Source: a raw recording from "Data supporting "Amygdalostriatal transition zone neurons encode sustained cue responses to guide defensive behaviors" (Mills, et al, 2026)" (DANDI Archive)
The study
The authors image Drd1a- or Drd2-expressing neurons of the amygdalostriatal transition zone (ASt), between the amygdala and the tail of the striatum, in freely moving mice. Mice do a Pavlovian task with reward and shock tones, or contextual fear conditioning. The study asks how these neurons represent threat and reward cues and how this relates to defensive behaviour.

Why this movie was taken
It is one of many sessions, here male Drd1a-Cre mouse K054 in the fear-conditioned context (context A) on day 4; the same mouse was also filmed in an unconditioned control context. A one-photon head-mounted Miniscope records a calcium indicator (not named) that brightens when a neuron is active. Left: fluorescence, mostly out-of-focus glow. Right: local change from each pixel's baseline (30th percentile in this clip), smoothed, with diffuse background subtracted; active cells are bright spots, and paired light and dark edges are residual motion. The movie is the authors' motion-corrected version, with fixed contrast and 5 raw frames averaged per frame (about 0.34 s). The clip lasts 59.57 s, starting 211 s into the recording, and was not chosen for its content. No stimuli are logged; behaviour is not shown. Scale is not recorded; orientation may be rotated or mirrored.

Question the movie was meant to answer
Do Drd1a-expressing ASt neurons change their calcium signal while the mouse is in the conditioned context, and if so, which, when and for how long?

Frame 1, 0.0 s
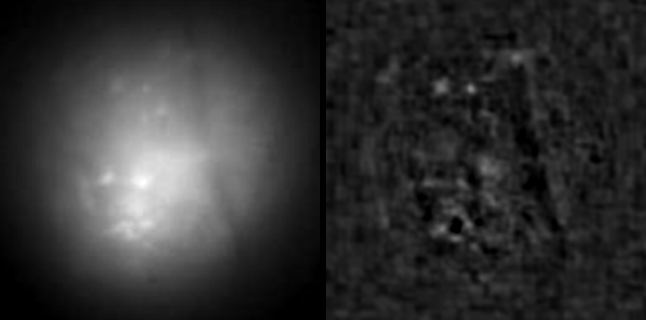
The Drd1a-expressing neurons of the ASt are probably mostly striatal-type GABAergic projection cells. In striatum generally, such neurons rest at a hyperpolarised potential and stay nearly silent until converging excitatory input, here plausibly from cortex, thalamus and amygdala, drives them to fire. Spiking opens voltage-gated calcium channels, and the indicator brightens as calcium enters, then fades over a second or so as calcium is cleared. Dopamine acting on D1 receptors would raise excitability rather than trigger spikes directly. The mouse is back in the place where it was conditioned, so the test is whether recalled contextual threat recruits these cells without any logged cue.

At the start the population is largely quiet, with only sparse, weak activity. Two neighbouring compact spots, and a fainter one beyond them near a dark, vessel-like band, stand modestly above baseline and are probably neurons with mildly raised calcium. The brightest cells in the raw fluorescence, clustered on the far side of the field from those spots, show only a patchwork of light and dark in the change signal. Their brightness therefore reflects resting calcium, indicator level or focus more than a current burst, and the dark hole among them could be a cell below its baseline or residual motion.

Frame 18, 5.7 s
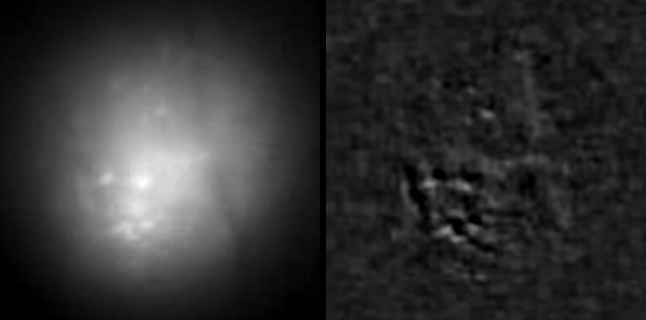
The two neurons that began slightly raised return toward baseline, with no sign of a new burst. One is nearly gone by about 2.7 s, while its neighbour lingers as a faint point for another second or two. This gradual, unequal fading fits calcium being pumped out of the cytoplasm and the indicator releasing it after firing that ended before or near the start of the clip. The spot by the vessel-like band also weakens, so all three may be decaying from one earlier shared event. A soft glow between the cluster and that band rises and falls around 3.7 s, more than tissue movement accounts for, and may be a brief, out-of-focus response.

From about 3.7 s, light and dark edges build up together around the bright cell cluster, with the dark edge mostly on the same side. A smaller pair appears at a cell nearer the fading neurons. Such a shared direction means the tissue shifted under the lens, probably as the mouse moved, so these are not recruited neurons. The dark hole noted earlier shrinks around 2–3 s but never wholly closes, and the shift does not fully explain it, so a cluster cell below its usual level is at least as likely as motion. Clear context-driven recruitment is not yet visible.

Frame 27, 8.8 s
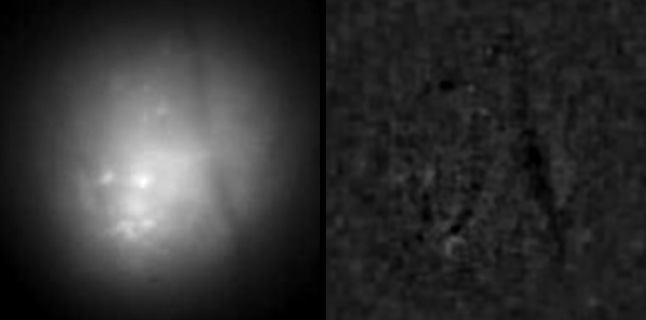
The Drd1a-expressing neurons stay mostly quiet, and what changes is mainly the tissue settling back. The light and dark edges around the bright cell cluster hold until about 6.1 s, then fade together and are almost gone by 8.1 s, as does the light edge at the cell near the earlier-active pair. In the raw fluorescence, the cluster keeps nearly the same brightness. Fading in step across cells fits the end of a brain shift better than many neurons clearing calcium at once. From about 8.4 s a faint spot appears at the cluster's outer edge, too weak to call firing.

From about 8.1 s, the vessel-like band darkens along its length, and by 8.8 s it is the strongest change. Haemoglobin absorbs excitation and emitted light, so the vessel may have widened or filled with blood; a sideways or focal shift could do the same, and the upper part earlier showed a light edge. One compact dark spot outlasts most of the motion edges. It lies on one of the two neurons that were active at the start, so that neuron has probably fallen silent and now sits below its usual level for this clip.

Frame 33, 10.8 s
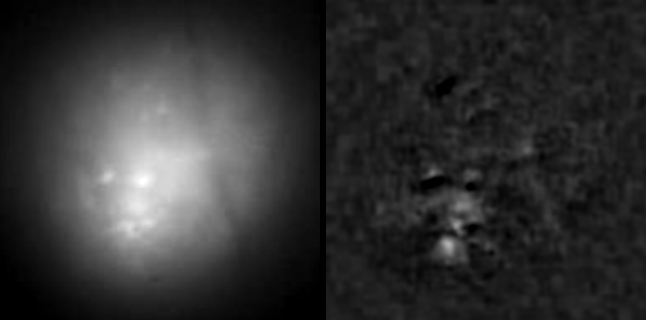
A small group of Drd1a-expressing neurons in the bright cluster has probably begun to fire, the first candidate recruitment in this clip. A broad spot at the cluster's edge farthest from the earlier-active pair brightens weakly to 9.1 s, dips, then climbs from 10.4 s. A broad glow nearer the cluster's middle and a compact cell between the two rise with it, and the raw fluorescence brightens there too. A fast rise like this fits calcium entry during spiking; near-simultaneous onset could reflect shared excitatory input, though out-of-focus cells or neuropil may contribute.

The brain also shifts again: at 10.8 s two neighbouring cells carry light and dark edges in the same orientation. A sideways shift of that size accounts for those edges but not for the rising spots, which favours calcium, although a change in focus is not excluded.

The vessel-like band loses its darkness by about 9.8 s, so that change was brief and favours displacement over sustained dilation, though a transient blood-volume change remains possible. The compact dark spot persists over the neuron that was active at the start, as expected if it stays silent.

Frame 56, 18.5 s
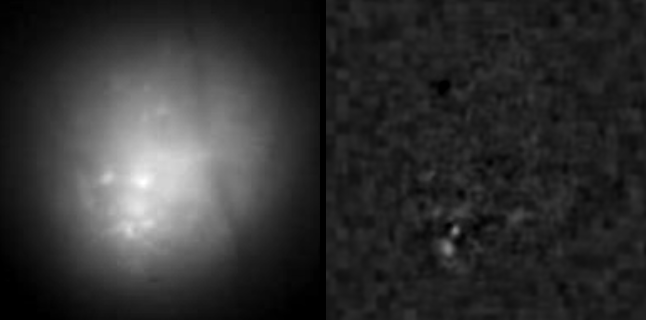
Drd1a-expressing neurons in and beside the cluster probably have raised calcium, each with its own time course. The outer cell, brightest near 11.1 s, dims by 13.5 s, brightens again from 14.5 s to a peak near 15.3 s, then halves in about two seconds. Its compact inner neighbour stays raised from about 11.5 to 15.5 s and stands out near 13.5 s, while the outer cell is dim. Both remain above baseline at 18.5 s, when nearly all motion edges have gone, which strengthens the case for calcium. Signal lasting this long suggests repeated spiking, probably from sustained or recurring excitatory input, rather than one brief burst. The outer cell's two peaks coincide with the largest tissue displacements, both in the same direction. It may fire as the mouse moves, or movement may tilt a deeper cell into focus.

A third cell, toward the vessel-like band, switches on between 14.5 and 15.5 s and then halves in about two seconds. It stayed dark at 11–12 s, when the tissue was displaced in nearly the same way, so it is very probably a firing neuron. The broad mid-cluster glow weakens even as the edges strengthen, as fading out-of-focus or neuropil calcium might. The dark spot over the neuron active at the start outlasts the edges, as a silent cell would.

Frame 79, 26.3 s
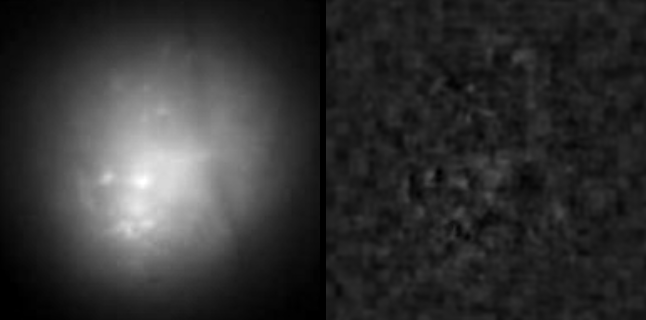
A second, spatially separate group of Drd1a-expressing neurons fires as the cluster pair declines, and its members start in sequence. Opposite the cluster, at the sites that were raised when the clip began, the cell near the vessel-like band and the small close neighbour of the brightest cell rise together at about 18.8 s. The brightest cell follows about 0.8 s later and peaks at 20.2 s. Its raw fluorescence also rises and the tissue is nearly still, favouring calcium over displacement. The lag suggests partly shared input that reaches or drives the cells at different times. Streaks joining the vessel-side cell to the small neighbour appear with those two and fade soon after 20 s. In still tissue they are probably dendrites, and the small spot may belong to the vessel-side cell's arbor rather than be a separate neuron.

The brightest cell loses half its signal in about two seconds, the vessel-side cell in about three, and the latter lingers faintly. Such unequal decay probably reflects firing that tapers differently in each cell.

The brightest cell had been the compact dark spot, so that spot was a quiet neuron. Its darkness need not mean inhibition, since frequent activity raises the percentile baseline. By 26.3 s the population is nearly quiet, with weak motion edges returning.

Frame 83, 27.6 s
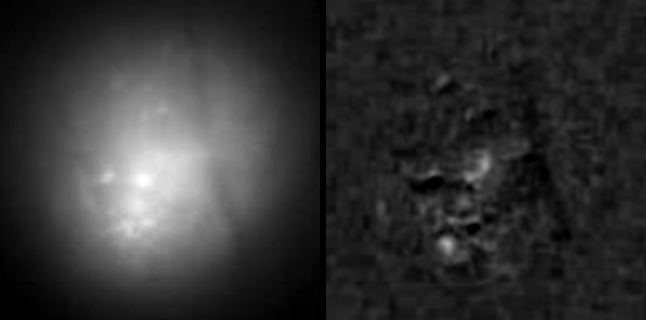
The tissue shifts again, and a Drd1a-expressing neuron between the cluster and the vessel-like band probably begins to fire with it. A glow there is weak at 26.9 s, before the strong edges, and condenses by 27.6 s beside the brightest cluster cell. Similar displacements at 10.8 and 17 s left this place dark, so calcium, perhaps in an out-of-focus cell, is more likely than displacement alone, although movement may shape its crescent outline.

From 27.3 s, cells across the field gain light and dark edges, most strongly at the cell on the cluster's side, and the vessel-like band darkens with them. The cell that fired around 20 s flips from dark to partly light within about a third of a second, more than the shift accounts for, so it may be starting to fire.

The compact spot at the cluster's outer edge grows quickly between 27.3 and 27.6 s with no strong dark partner of its own. As at 11 and 15 s, it brightens while the tissue moves in the same direction, so it may be a neuron firing with movement or a deeper cell tilted into focus. Persistence after the tissue settles would support calcium.

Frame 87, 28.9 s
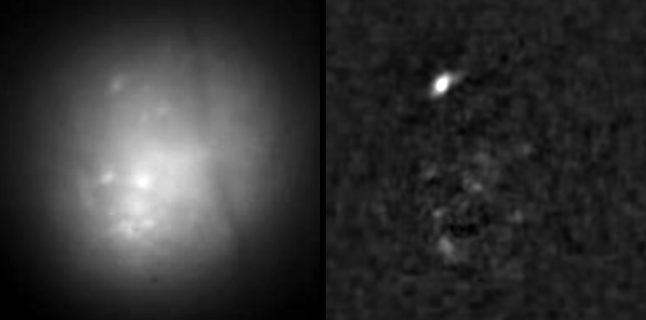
One Drd1a-expressing neuron fires strongly while only weak, brief signals appear elsewhere. It occupies the same place as the brightest cell of the group active around 20 s. It brightens by 27.9 s, climbs steeply by 28.3 s and stays bright through 28.9 s, while motion edges fade elsewhere. The raw fluorescence brightens at the same spot, so calcium entry during a burst is far more likely than displacement, and its light-and-dark pair at 27.6 s probably included the start of this rise. Its partners from around 20 s do not clearly join in, so their input is not always shared. A short tail toward the vessel-like band may be a proximal dendrite or a small close neighbour.

The glow between the cluster and the vessel-like band and the spot at the cluster's outer edge weaken over about a second as the tissue settles. The glow exceeds what that displacement produced before, so a short burst remains likely there; the outer spot cannot be separated from a focal change. The cell toward the vessel-like band that fired near 15.5 s also brightens weakly at about 28.3 s. The vessel-like band's darkness fades with the edges, again favouring movement over sustained dilation.

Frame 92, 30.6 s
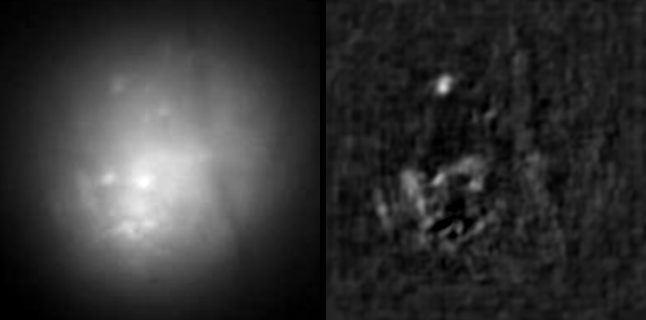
The strongly active Drd1a-expressing neuron winds down as another probably starts to fire on the cluster's flank. The first cell's signal holds near its peak to about 29.3 s, then dims steadily, but is still well above baseline at 30.6 s. Because the fade starts while the tissue is still, it probably reflects calcium clearance as spiking slows or stops, with the indicator's own kinetics contributing. The short tail toward the vessel-like band is lost by about 29.6 s, before the cell body dims much, as a thin dendrite clearing calcium faster might do, though a small neighbour falling silent would look the same.

From 30.0 s the brain shifts again, and by 30.6 s light streaks and dark gaps outline the cluster together. The vessel-like band now lightens instead of darkening, suggesting a different direction or focal change. Most of these edges are not recruitment. The exception is an oval patch on the flank facing away from the vessel-like band, which climbs steeply from 30.3 s, far more than a sideways shift accounts for. It is probably a neuron starting to fire, perhaps with movement. One compact mid-cluster spot stayed faintly raised through the still period, so it may be a weakly active neuron. The outer-edge spot also persisted faintly until about 30.0 s, so some calcium there remains possible.

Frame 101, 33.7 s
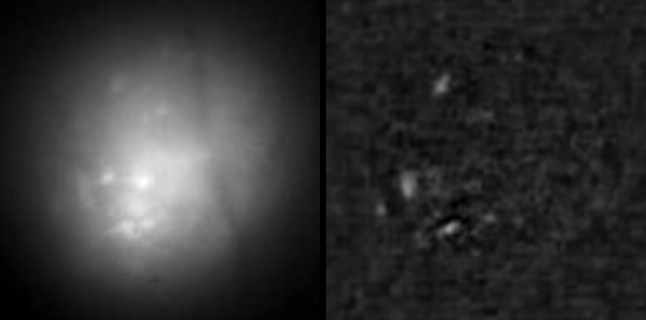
Two Drd1a-expressing neurons wind down together, the one that burst at 28 s and one on the cluster's flank. The first dims mainly between 31.0 and 32.3 s, then more slowly, and is still above baseline at 33.7 s, with no second burst. This slow tail probably reflects occasional spiking after the main burst, although slow calcium clearance and indicator kinetics could also prolong it.

The flank cell peaks near 31.3 s, stays compact as its motion streak disappears, and still keeps about two thirds of its signal at 33.7 s. The tissue is by then almost back in place, so calcium after a burst explains this far better than displacement.

The brain settles again after about 31.6 s, as the edges around the cluster fade together. The vessel-like band goes from light to partly dark within a second and then loses its contrast, which fits movement better than a vascular response. The mid-cluster spots fade with the edges, so sustained firing there now looks less likely. A spot at the cluster's far edge, near the inner cell active around 13.5 s, strengthens by 31.6 s and lingers after the shift has passed. It is probably a firing neuron too, though its dark borders leave room for some displacement.

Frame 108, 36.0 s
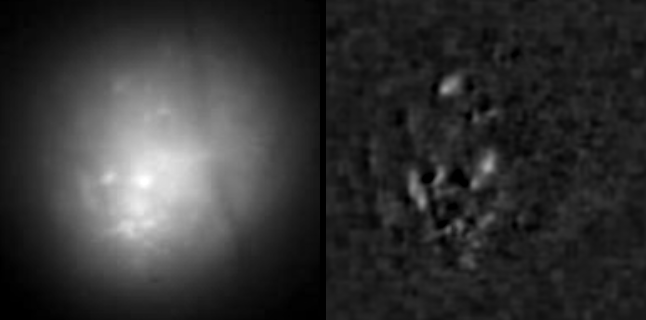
A new Drd1a-expressing neuron probably starts firing between the bright cluster and the vessel-like band. It emerges as a diffuse glow at 35.0 s, sharpens by 35.3 s and is brightest around 35.7–36.0 s, and no equally strong dark partner flanks it. Calcium entry building over several spikes fits this rise of about a second better than displacement, which accounts for little of it. It lies where a glow condensed near 27.6 s, so that candidate was probably this cell.

The neuron that burst at 28 s keeps fading until about 35.3 s, then brightens and widens. A second burst is possible, but by 36.0 s its signal has shifted toward the vessel-like band, as have the light edges of the cluster cells, so movement could explain much of the change. The oval flank spot weakens by 35.0 s, before it distorts into streaks, which fits declining calcium. The new cell's tail at 36.0 s may be the brightest cell's motion edge rather than a dendrite.

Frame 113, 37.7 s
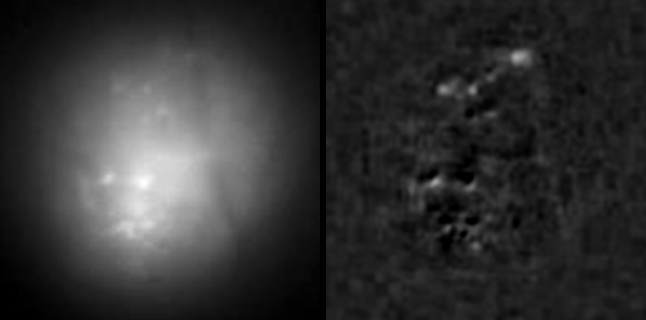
A Drd1a-expressing neuron beside the vessel-like band starts firing as the neuron that burst at 28 s fades. Its signal appears faintly at 36.7 s and climbs steadily to 37.7 s, while motion edges around the cluster weaken and no strong dark partner flanks it, so calcium entry over repeated spikes is more likely than displacement. It is the vessel-side cell of the group active around 20 s, in the same place.

The small close neighbour of the 28-s neuron rises within about 0.2 s of it, just as it did near 18.8 s, and a beaded streak again links the two. This repeat makes a dendrite of the vessel-side cell, with the small spot as part of it, more plausible, though tightly coupled separate cells or residual motion could look the same. The brightest member of the group does not clearly fire again, so input to the group is only partly shared.

The candidate between the cluster and vessel-like band fades nearly to baseline by 37.7 s, halving in about one second. That is faster than the other bursts and fits a short one, although cluster edges fade with it and a change in focus may contribute.

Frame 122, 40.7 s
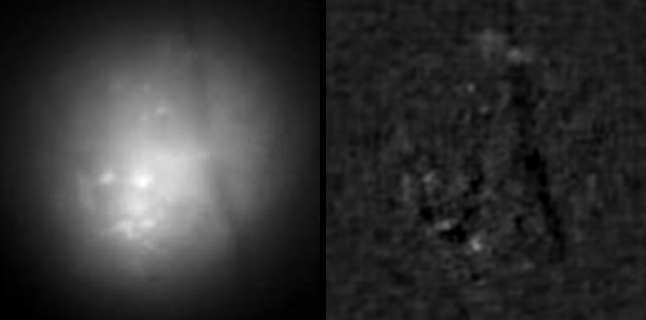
The vessel-side Drd1a-expressing neuron passes its peak and winds down, and the small group it belongs to falls quiet unevenly. Its signal holds to about 38.4 s, then falls to roughly half by 40.7 s, as expected when calcium is cleared after spiking slows. The 28-s neuron is nearly at baseline by 39.7 s, while its small neighbour lingers as a faint point, following the vessel-side cell instead. The beaded link is lost by about 39.0 s, before the cell body fades, which suits a thin dendrite but also ending motion.

Cluster edges strengthen to about 38.7 s and then collapse, yet a small spot at the cluster's outer edge stands out by 39.7 s and persists. It lies about two cell widths from the outer-edge spot seen between 11 and 28 s, so it is probably a different neuron with raised calcium. A diffuse glow appears beside the vessel-side cell by 40.4 s, possibly an out-of-focus neuron.

The vessel-like band darkens along its length by 40.7 s while cell edges stay weak, as at 8.8 s. That keeps a blood-volume change plausible, though a focal or sideways shift could do the same.

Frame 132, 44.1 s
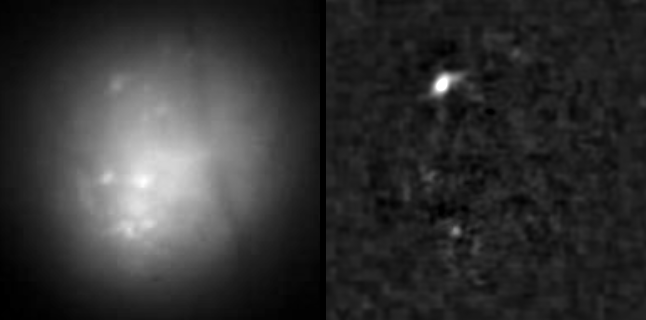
A Drd1a-expressing neuron fires strongly in otherwise still tissue. It is the 28-s neuron bursting again, in the same place and beside the same small neighbour. It is barely above baseline at 43.1 s, clearly raised at 43.4 s and intense by 44.1 s, and the raw fluorescence brightens there while motion edges stay weak. Such a rise within about a second fits calcium entry during a fresh spike burst. A tail toward the vessel-like band appears with the burst, so a proximal dendrite is more plausible than motion. The vessel-side cell and the glow beside it keep fading, so any input they share does not always drive them together.

The vessel-like band darkens most near 41.4 s and largely recovers by 42.4 s. That quick reversal favours a focal or sideways shift over dilation, though a brief blood-volume change remains possible. The small outer-edge cluster spot fades from about 41.4 s while the tissue barely moves, as clearing calcium would. A compact spot further in, where a cell was active around 13.5 s, emerges over the same second and persists, probably a weakly firing neuron.

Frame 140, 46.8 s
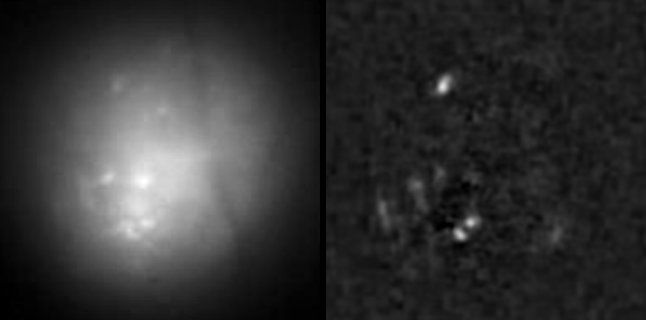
The strongly bursting Drd1a-expressing neuron passes its peak and winds down. It stays intense through 44.4 s, then dims steadily while remaining well above baseline at 46.8 s, as expected when calcium is cleared after spiking slows, perhaps with some continued firing. Its tail is lost by 45.1 s, before the cell body dims much. The same order followed the 28-s burst, so a thin dendrite clearing calcium faster is more plausible, although a small neighbour falling quiet still fits.

In the cluster, the persistent inner spot gains a close partner from about 44.4 s, and both brighten to 46.8 s while the tissue hardly moves. They are probably two neurons, or two parts of one, becoming active together. Ring-like outlines and then streaks appear at the cluster's flank over the same period, so a change in focus may add to the picture, but sideways displacement explains little of the pair. The dark patch beside the pair may be exaggerated by background subtraction. The vessel-side cell does not reactivate, so this burst spread to no clear partner in its own group.

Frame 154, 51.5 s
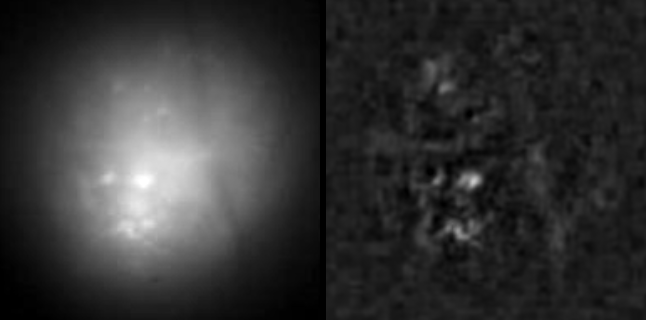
The burst that began near 43.4 s is ending: the Drd1a-expressing neuron dims fastest up to about 49.1 s, then stays as a weak spot to 51.5 s, probably through slow calcium clearance or occasional remaining spikes. A broad, soft glow grows beside it from about 47.1 s, is brightest near 49.1 s and then fades. With no matching dark partner, it may be an out-of-focus neuron or neuropil becoming active as its neighbour winds down, though a focal shift is possible.

In the cluster, the inner pair fades slowly but is still present at 50.8 s, when the flank streaks have weakened, making calcium there more credible.

Between 51.2 and 51.5 s, the brightest mid-cluster cell rises abruptly, in the raw fluorescence too. At the same moment a second signal rises beside the inner pair, deeper in the cluster, and the pair distorts into wavy streaks. The vessel-like band lightens as well, so displacement or refocusing probably contributes to the streaks. A sideways shift of this size nevertheless explains little of either rise, so two neurons are probably starting to fire almost together.

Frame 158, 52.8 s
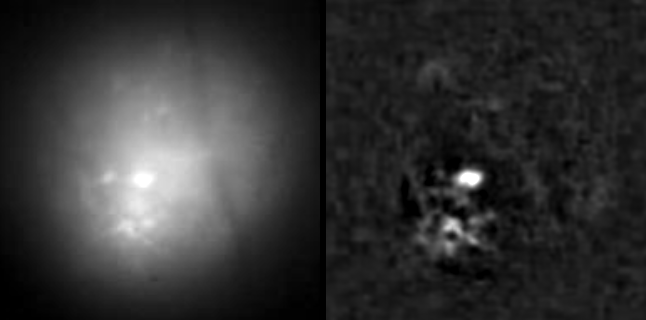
Two Drd1a-expressing neurons in the cluster are now probably firing together. The brightest mid-cluster cell climbs at every step from 51.5 to 52.8 s, filling from an uneven, two-part patch into one intense oval, and the raw fluorescence brightens there; the display reaches its ceiling, so its true shape at the peak is hidden. The light edge along the vessel-like band fades by about 52.5 s while this cell keeps rising, so the shift cannot easily explain the climb. Calcium building up over repeated spikes fits better. Dark patches deepen beside the cell, but none is as strong as the signal, and background subtraction could exaggerate them.

Further into the cluster, a second cell climbs over the same second, inside streaks that strengthen and break into a ring of light around a dark centre. Displacement or several overlapping cells may shape the ring, but the rise at its bright inner side far exceeds what the sideways shift produces. Near-simultaneous onset in the two cells suggests shared excitatory input. The spot at the cluster's outer edge also brightens from about 52.2 s, again as the tissue moves in the direction that accompanied its earlier rises.

Opposite the cluster, the weak remaining signals fade to a faint arc, so activity has not spread across the field.

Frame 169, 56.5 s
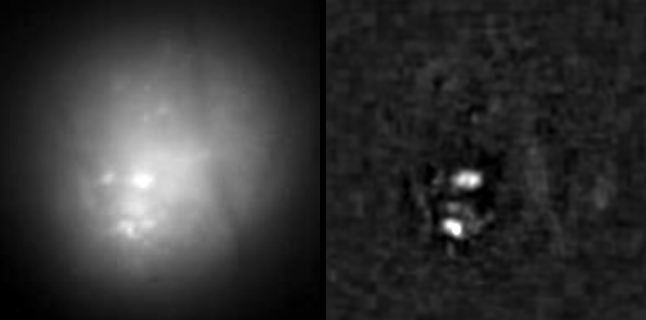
The deeper Drd1a-expressing neuron fires harder while the brightest mid-cluster cell winds down. After pausing around 52.8–53.5 s, the deeper cell's signal nearly doubles by 55.2 s and is still strong at 56.5 s, while the surrounding streaks fade. A signal that grows and persists while motion edges weaken fits calcium entry from repeated spikes, and the two-step climb suggests a second wave of firing. A thin streak running from the cell is nearly gone by 56.5 s; it could be a dendrite or residual motion.

The mid-cluster cell peaks near 53.2 s, then dims and again shows two parts, as calcium clears after spiking slows. Two closely packed neurons could produce that shape, though a small shift could too. The offset peaks suggest overlapping but not identical drive. The outer-edge spot peaks at about 53.2 s and halves in two seconds although the tissue stays displaced, which makes calcium there more credible than displacement alone.

The vessel-like band lightens faintly from 54.5 s, so some displacement or focal change persists. A diffuse glow beyond the band, on the side away from the cluster, rises over 53–55.5 s and may be an out-of-focus neuron. Opposite the cluster, the faint arc fades and the earlier bursting neurons stay quiet.

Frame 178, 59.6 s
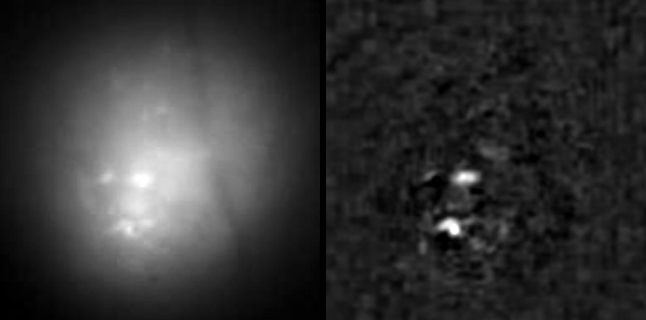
Both active Drd1a-expressing neurons in the cluster keep their calcium high to the end of the clip. The deeper cell holds nearly steady to 58.6 s while the streaks around it fade, so ongoing spiking is more likely than displacement. The mid-cluster signal dims only slightly and keeps its two parts through this still period, which makes two closely packed neurons more credible than a shift.

From 59.2 s the tissue moves again: the deeper cell bends into a crescent above a dark patch, the nearby cluster cell gains light and dark edges, and the vessel-like band loses its faint lightness. The outer-edge spot stays dark although the shift resembles the one near 28 s, so displacement alone did not create its earlier rises. A diffuse patch appearing between cluster and vessel could be the candidate from around 35 s, but its timing makes movement equally likely.

Across the minute, this movie shows sparse, staggered activity, sometimes shared by neighbours and lasting seconds, with several neurons firing more than once. Cluster onsets often accompany tissue movement, whereas some bursts opposite the cluster come in still tissue. Whether the conditioned context drives any of it cannot be judged from this clip without behaviour.

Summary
Drd1a-expressing ASt neurons are probably mostly striatal-type GABAergic cells. In striatum, such cells rest hyperpolarised and fire only when excitatory input drives them to threshold [PMC11057506]. Spiking admits calcium, the indicator brightens, and the signal fades over seconds as calcium is cleared; here bursts typically lost half their signal in two to four seconds.

Over this minute, activity was sparse and staggered. Three weakly raised sites opposite the cluster faded at the start. A compact inner cluster cell was probably active around 11–18 s, and a cell between cluster and vessel-like band near 15.5 s. Opposite the cluster, a vessel-side cell and a small linked spot rose at 18.8 s, and a brighter neuron followed 0.8 s later. That neuron burst again near 28 and 43.4 s. A flank cell fired from about 30.3 s and faded over many seconds, a cell beside the cluster rose near 35.7 s, and the vessel-side cell returned near 37 s. An inner cluster pair rose from about 44.4 s. A mid-cluster and a deeper cell then rose almost together near 51.4 s and stayed high to 59.6 s. Recurrent tissue shifts produced many paired edges that were not firing.

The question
Partly. Individual Drd1a neurons do change their calcium signal in the conditioned context. The clearest are the neuron opposite the cluster (19.5–25 s, 28–35 s and 43.4–51.5 s), the vessel-side neuron (from 18.8 s and about 37–41 s), the flank neuron (30.3–39 s) and the two cluster neurons (51.4 s to the end). All exceed what sideways tissue shift produces. The spot at the cluster's outer edge (11, 15, 28 and 53 s) stays uncertain, because it rises with shifts in one direction and could be a cell brought into focus. Most of the field stays near baseline, as at 26.3 s. The clip does not show that the context or fear causes the activity. In one minute of the same mouse in the control context, the field lines up and a spot at the bursting neuron's site also brightens strongly twice, so its bursting is probably not exclusive to the conditioned context. A comparison needs behaviour, whole sessions and many cells and mice.

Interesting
1. The vessel-side cell and the small spot beside the bursting neuron rise together twice, within 0.2 s, joined by a beaded link, while the bursting neuron follows once and otherwise fires without them. The small spot may be the vessel-side cell's dendrite, with the bursting neuron sharing only part of the input. Moderately sure. Test with source extraction over the whole session and two-photon imaging of the link.

2. Several onsets in and beside the cluster (near 10.3, 14.7, 27, 30.3 and 35.2 s) fall at tissue shifts, but the bursting neuron's rises near 19.6 and 43.4 s do not. Some cells may encode movement rather than threat; in other striatum, cells respond around self-initiated movement, each on only a small fraction of occasions [PMC11057506]. Low to moderate confidence, since movement also disturbs the image. Test by aligning activity to head acceleration and freezing, with an activity-independent second fluorophore.

3. The deeper neuron, bright at 59.6 s, lies within a few micrograph pixels of the inner cell active near 13.5 s, close to the spot at 33.7 s, and on the dark hole at 0.0 s. One neuron may be firing repeatedly, its dark phases being quiet beneath a raised baseline. Moderately sure for 13.5 s, less so for 33.7 s, because close neighbours overlap in one-photon images, where out-of-focus cells can also create false correlations [PMC11057506]. Test by demixing footprints over the full recording.

